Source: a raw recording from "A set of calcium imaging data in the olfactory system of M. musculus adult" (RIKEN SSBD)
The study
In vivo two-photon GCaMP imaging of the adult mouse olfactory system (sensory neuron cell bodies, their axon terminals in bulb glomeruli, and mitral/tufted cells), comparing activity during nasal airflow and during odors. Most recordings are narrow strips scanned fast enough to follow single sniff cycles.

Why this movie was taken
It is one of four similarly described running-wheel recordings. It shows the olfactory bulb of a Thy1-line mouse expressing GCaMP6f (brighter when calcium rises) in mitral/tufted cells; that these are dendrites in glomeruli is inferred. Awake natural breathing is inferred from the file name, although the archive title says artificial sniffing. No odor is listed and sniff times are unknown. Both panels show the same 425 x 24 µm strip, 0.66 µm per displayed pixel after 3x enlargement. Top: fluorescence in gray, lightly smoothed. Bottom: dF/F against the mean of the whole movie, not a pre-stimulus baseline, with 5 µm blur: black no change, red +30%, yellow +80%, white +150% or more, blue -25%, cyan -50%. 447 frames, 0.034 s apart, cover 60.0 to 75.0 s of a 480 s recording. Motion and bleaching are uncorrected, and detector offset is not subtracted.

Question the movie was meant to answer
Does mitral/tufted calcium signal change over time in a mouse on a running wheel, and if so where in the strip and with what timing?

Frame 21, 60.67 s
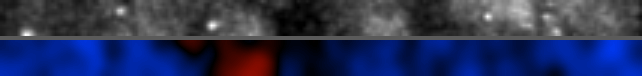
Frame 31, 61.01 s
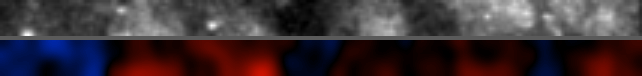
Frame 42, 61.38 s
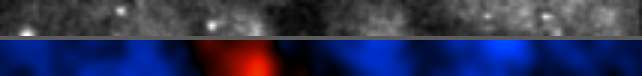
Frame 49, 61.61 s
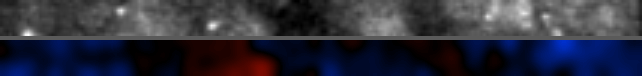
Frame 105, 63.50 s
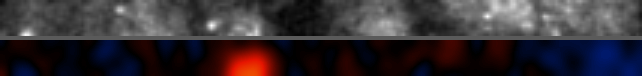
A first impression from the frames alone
The bordering glomerulus switches from leading responder to non-participant, then recovers. The bordering patch is among the strongest tufts in the broad rise near 61 s and responds largely alone until about 63.6 s. In the larger broad events at 68.71, 69.85 and 72.17 s it stays near or below its mean, while its neighbour becomes a strong participant. It recovers at 74.70 s. A glomerulus changing its membership in shared events within seconds, with no listed odor, could reflect a change in sniff pattern, locomotor state, arousal or inhibitory gain. Low values against the movie mean are not evidence of inhibition by themselves, because its early responses raise that mean. Slow focus drift remains possible, although the recovery argues against bleaching.

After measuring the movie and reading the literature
One patch dims slowly while neighbours do not
In one 15-second clip of an awake mouse's smell centre, one patch was brighter for its first four seconds and then settled to a lower level than its neighbours' pattern would predict, but the measurements do not show that it left and rejoined the activity they share.

Tests that would decide the claim cannot be run here: no breathing, wheel or pupil trace, no depth reference, 15 s of 480 s, and an unreadable source paper.

Most of this strip brightens and dims together; five territories outside the patch correlate 0.68-0.83 with each other's mean. Bulb-wide odor-free rises are known to accompany sniff bursts in awake mice (PMC3610170); that cause is inferred here.

The patch beside the dark gap differs. As the first reader saw, it is bright until about 63.8 s, near its movie mean at 68.71, 69.85 and 72.17 s (-2, -1, -1%), then +42% at 74.70 s. The adjacent bright spot keeps its amplitude and shifts are sub-pixel, though another spot fades, so axial drift is unlikely rather than excluded.

The interpretation, a switch out of shared events and back, is not supported. First, later rises measured from the patch's own trough are 0.32, 0.13 and 0.38, below the neighbour in 3 of 3 events but close to two other territories in 3 of 3 (0.40-0.43, 0.13-0.17, 0.38-0.39). They are also not above random alignment (p=0.32), so the movie shows neither participation nor absence. Second, slope against the other territories was -0.10 early and +0.48 late, opposite to the claim, p=0.058; an injected switch would have been detected 94% of the time. Third, the floor was still low at 74 s, so the 74.7 s event is one transient rather than a recovery.

Some results favor the reader. Trough to peak, the patch rises as much as its neighbour at 61 s (0.48 each), although its rise starts earlier and peaks 0.3 s later. Sniff-band coupling falls late, along with the patch's own band amplitude.

What remains is a slow fall of 0.16 in the patch floor (0.23 in its core), seen in 1 of 6 bright territories, with windows chosen after the fact. On top of it lies weak fast coupling (r=0.35 after slow change is removed; 0.69-0.82 elsewhere). The fall, together with a mean raised by early events, makes later rises end near zero. Across four movies, 2 of 18 territories are uncorrelated with the rest in raw signal, and 1 of 18 after slow change is removed.

Glomerulus-specific resting activity (PMC13116878) and uneven sniff locking (PMC7378796) are published. This is best filed as a new case of a known kind. Cause is untested.

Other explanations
1) Genuine switch out of and back into shared events (about 7%). For: P/N rise ratio about 1.0 at 61.08 s, then 0.63, 0.24, 0.58; sniff-band correlation of the core falls from 0.22-0.48 to 0.15-0.25. Against: slope change has the wrong sign, P equals C and D late, other early P events are private, floor has not returned at 74 s.
2) Slow state-dependent drop in this territory's drive (about 15%). For: fall is confined to P among six bright territories. Against: one transition, post hoc windows, no state variable.
3) Focus drift or brain motion (about 5-8%). For: no depth reference. Against: spot amplitude steady, shifts sub-pixel, correlation of P with shifts -0.17 and -0.22. One spot (x 487) did fall, 0.534 to 0.497 and 0.440 by the end, and s120 moved about 0.9 px at 72.6-74.3 s, so some slow movement exists elsewhere.
4) Bleaching: unlikely, because P reaches +42% at 74.70 s and neighbours do not fall; a floor fall alone would not exclude it.
5) Neuropil bleed-through as a contributor to P's fast correlation and late rises (about 30%, not exclusive). For: the core is less correlated than P as a whole (0.23 versus 0.35) and gap-core sniff-band r is 0.26. Against: gap dF only 0.009 and core 0.100 at 72.2 s.

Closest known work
Nearest opened: PMC13116878, awake basal glomerular activity is glomerulus-specific, stable over days, dependent on airflow and cholinergic input, with ongoing calcium fluctuations at faster sampling. Differs: ratiometric, mixed neurons, no event-by-event co-activity.
PMC3610170 (opened): GCaMP2 in mitral/tufted cells, awake; sniff bursts raise fluorescence across the bulb even in clean air. Differs: global signal, no private glomerular schedule in the passages read.
PMC7378796 (opened): awake, odor-free; 68.9% of tufted and 17.9% of mitral cells lock to sniffs. Differs: cell-level, sniff-averaged.
PMC11908152, PMC6597857: search results only, not opened.
Left as possibly new: only the within-seconds slow fall of one territory, n=1 transition in one clip, unexplained.

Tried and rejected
Needed tests that cannot be run: sniff, wheel and pupil alignment; the full 480 s; reference dye or volume; reading the source paper.
Run: slope switch with shift null and positive control; sliding slope in four movies; peak coincidence, high-pass correlation, floor test, rises per territory; territory count; motion and spots.
Against my own first reading: P is not wholly independent (high-pass r=0.35); its 61 s rise is large when measured trough to peak; late rises are not above random alignment; sniff-band coupling falls late, though P's own band amplitude also falls (0.079 to 0.044 in the core).
Could processing make it? The movie-mean zero helps create the 'near zero' late values. Width-wise averaging can mix neighbouring tissue into P. The 15-s excerpt can make chance clustering look like a state. 8-bit display, gamma and smoothing affect size (traces are gamma-inverted display values) but would not act on one territory at one time.

